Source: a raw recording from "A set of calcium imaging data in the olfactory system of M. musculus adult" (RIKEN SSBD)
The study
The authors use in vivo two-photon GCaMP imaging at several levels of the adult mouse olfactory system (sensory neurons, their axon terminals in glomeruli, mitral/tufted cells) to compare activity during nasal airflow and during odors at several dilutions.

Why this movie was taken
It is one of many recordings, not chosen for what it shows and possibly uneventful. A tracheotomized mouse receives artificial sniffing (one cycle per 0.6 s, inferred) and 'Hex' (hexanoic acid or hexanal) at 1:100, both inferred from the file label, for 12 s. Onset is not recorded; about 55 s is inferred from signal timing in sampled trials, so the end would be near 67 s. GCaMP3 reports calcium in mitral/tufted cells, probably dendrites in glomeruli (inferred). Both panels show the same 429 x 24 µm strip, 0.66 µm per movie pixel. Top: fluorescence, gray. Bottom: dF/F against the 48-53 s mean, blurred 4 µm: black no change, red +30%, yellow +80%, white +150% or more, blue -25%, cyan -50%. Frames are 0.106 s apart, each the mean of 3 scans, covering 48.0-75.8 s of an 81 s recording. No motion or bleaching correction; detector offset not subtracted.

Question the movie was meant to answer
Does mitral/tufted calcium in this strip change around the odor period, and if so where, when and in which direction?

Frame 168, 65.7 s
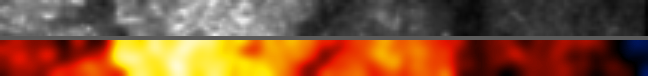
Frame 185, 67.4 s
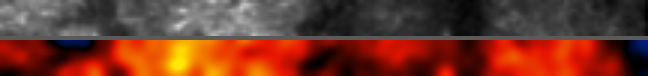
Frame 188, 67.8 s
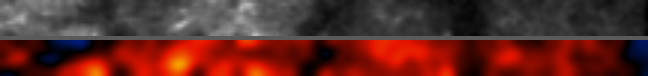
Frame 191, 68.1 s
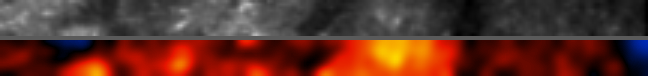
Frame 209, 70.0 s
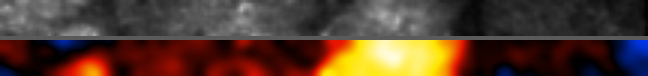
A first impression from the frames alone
The dim neighbour's course at offset is non-monotonic: one missed sniff and a deep dip before it recovers. Seen (notes): the dim neighbour peaks near 60% at 66.8 s, skips the next sniff, drops to about 13% at 67.6 s, then fires on the following sniff at the preserved phase. The strong patch gives only a weakened pulse at 67.2 s. Inference: a smooth fall in odor acting on a sensitive, unblocked receptor would not give a dip followed by a response larger than before. Possible causes are a brief flow or pressure disturbance at valve switching, strong transient inhibition, or a short recovery time for blocked axons. The small tissue shift at 67.0 s coincides and could be a mechanical sign of the valve event.

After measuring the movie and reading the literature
One skipped sniff before a smell after-response
When a 12-second smell ends, one input station in the mouse olfactory bulb gives no detectable response to the next sniff, although its neighbour still responds weakly on time, and then answers the following sniffs more strongly than late in the smell; this happened in all four recordings examined, all from one place and one smell.

The observation is real and repeats in 4 of 4 recordings, all from one field with one odor at one dilution. Its cause is untested: there is no valve or flow trace, no blank, no other concentration and no receptor-axon movie of this site.

In this strip a strong patch (A) responds steadily to odor. Its dim neighbour (B) responds hugely at first, declines within about eight sniffs, then pulses with every 0.6-s sniff, slightly later than A. At odor end B loses one pulse. In FOV2_7 it falls smoothly from 66.78 s to a minimum at frame 186 and returns on the sniff grid at 67.94 s. With indicator decay removed, B's drive in the missed sniff is 0.01, -0.02, -0.10 and -0.03 in the four recordings, against about 1.5 before; the next two sniffs give about 1.4 and 2.3 times the late-odor drive. Injecting known pulses shows the limit: the response is under roughly 20% of normal, not provably zero. The fall has B's ordinary decay, so 'missed sniff' and 'deep dip' are one event and need no extra suppression. The missed sniff comes 20 sniffs, 12 s, after the first odor-driven one in 4/4, so it is probably the first after valve closure.

Flow did not stop: A pulses on time at 28-50% of its usual drive in 4/4. The right-hand patch fires more in that sniff in three, but not in FOV2_10. A partial flow or valve transient remains open. The tissue shift is real here (about 1 um) but absent in FOV2_6, where the miss is equally complete, and moving the measured region by 8 pixels changes nothing. Simple leakage from A is unlikely, since A kept more than B. Frame averaging, smoothing and gamma cannot remove a single pulse.

The likeliest account is an over-driven, sensitive glomerulus that fails on the first weakened sniff and recovers by the next. The nearest paper opened, Conway et al. (PMC11633753), shows decline and delayed rebound in the most sensitive glomerulus and ascribes them to depolarization block in receptor neurons. Against a simple version, B fired on every odor sniff to the end and its initial response was its largest. Adaptation to a step down, two inputs, or circuit inhibition remain possible; persistent post-odor responses in bulb output are known (PMC13066794).

What is left as new is narrow: the sniff-resolved loss of one response before the rebound, in one glomerulus. The source paper could not be read and may show it. Graded concentration steps with receptor-axon imaging would separate the accounts.

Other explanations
1. Flow or pressure interruption at valve switching. Against: A pulses on its grid in that sniff in 4/4, R exceeds all prior sniffs in 3/4, and phase is kept afterwards. A full interruption is refuted; a partial change, or an odor/humidity transient from the valve, is untested (no trace, no blank). 8%.
2. Tissue shift or focus. For: FOV2_7 shifts ~1.5 px (1 um) at 66.8-66.9 s, FOV2_9 has a brief local jump at ~67.0 s. Against: FOV2_6 has no shift above 0.6 px in x, with an equally complete miss; moving the B region by up to 8 px changes the missed drive only to between -0.11 and +0.09 in 4/4. Some edge strips of B are not near zero (up to +0.50 and -0.55 in FOV2_7 and FOV2_9). 2%.
3. Circuit inhibition at intermediate odor, or bulbar offset rebound. For: R rises in the silent sniff (3/4); PMC13066794 doubts a purely sensory origin of post-odor responses. Against: R does not rise in FOV2_10, R peaks late (+0.2 s against B's +0.05-0.1 s), and no suppression beyond indicator decay is seen. 25%.
4. Two inputs: a high-concentration one ending with the odor and a high-affinity one recovering a sniff later. Against simple leakage from A: A keeps 28-50%, B shows under ~20%. 15% for a non-leakage version.

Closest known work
PMC11633753 (opened; Conway 2024), nearest: SAME - the most sensitive glomerulus declines in strong odor and rebounds after it, with a delay that grows with stimulus strength; attributed to depolarization block. DIFFERS - odor ethyl tiglate; near-complete, below-baseline adaptation; no sniff-by-sniff offset in the passages read. Left as new: a glomerulus still firing each sniff loses one sniff at offset, while a neighbour keeps part of its response, and then rebounds on the sniff grid.
PMC13066794 (opened in passages): SAME - persistent post-odor responses in mouse mitral/tufted glomeruli, anticorrelated with odor responses. DIFFERS - population analysis at 15-19 Hz; no one-sniff silence in passages read.
PMC8059884 (opened in passages): inhalation-linked adapting and suppressive glutamate input that accounts for calcium; no such offset in passages read.
PMC3578271 (abstract only): juxtaglomerular neurons code odor offset.

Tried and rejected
Results against or limiting the reading: R's rise fails in FOV2_10; 'exactly zero' is tau-dependent; 20% pulses would not reliably show as a bump; some edge strips of B are off zero, up to ±0.55; the first recovered pulse is only 1.4 times, and its dF/F peak only equals, the last odor pulse; B's last odor sniffs are not fading.
Methods dropped: image registration jumps by many pixels in FOV2_9 near 67 s, first version failed; the FOV2_10 decay of 0.98 s and gap of 2.95 printed in a check came from a peak search ending too early, redone in a check (0.43 s).
Could processing produce it? Averaging three scans (0.106 s) is finer than B's pulses, and light smoothing or display gamma is monotone and cannot delete one pulse of about twenty; no saturation in B. Baseline choice only scales B. The 24-um strip cannot show the rest of the glomerulus, and the excerpt ends at 75.8 s.

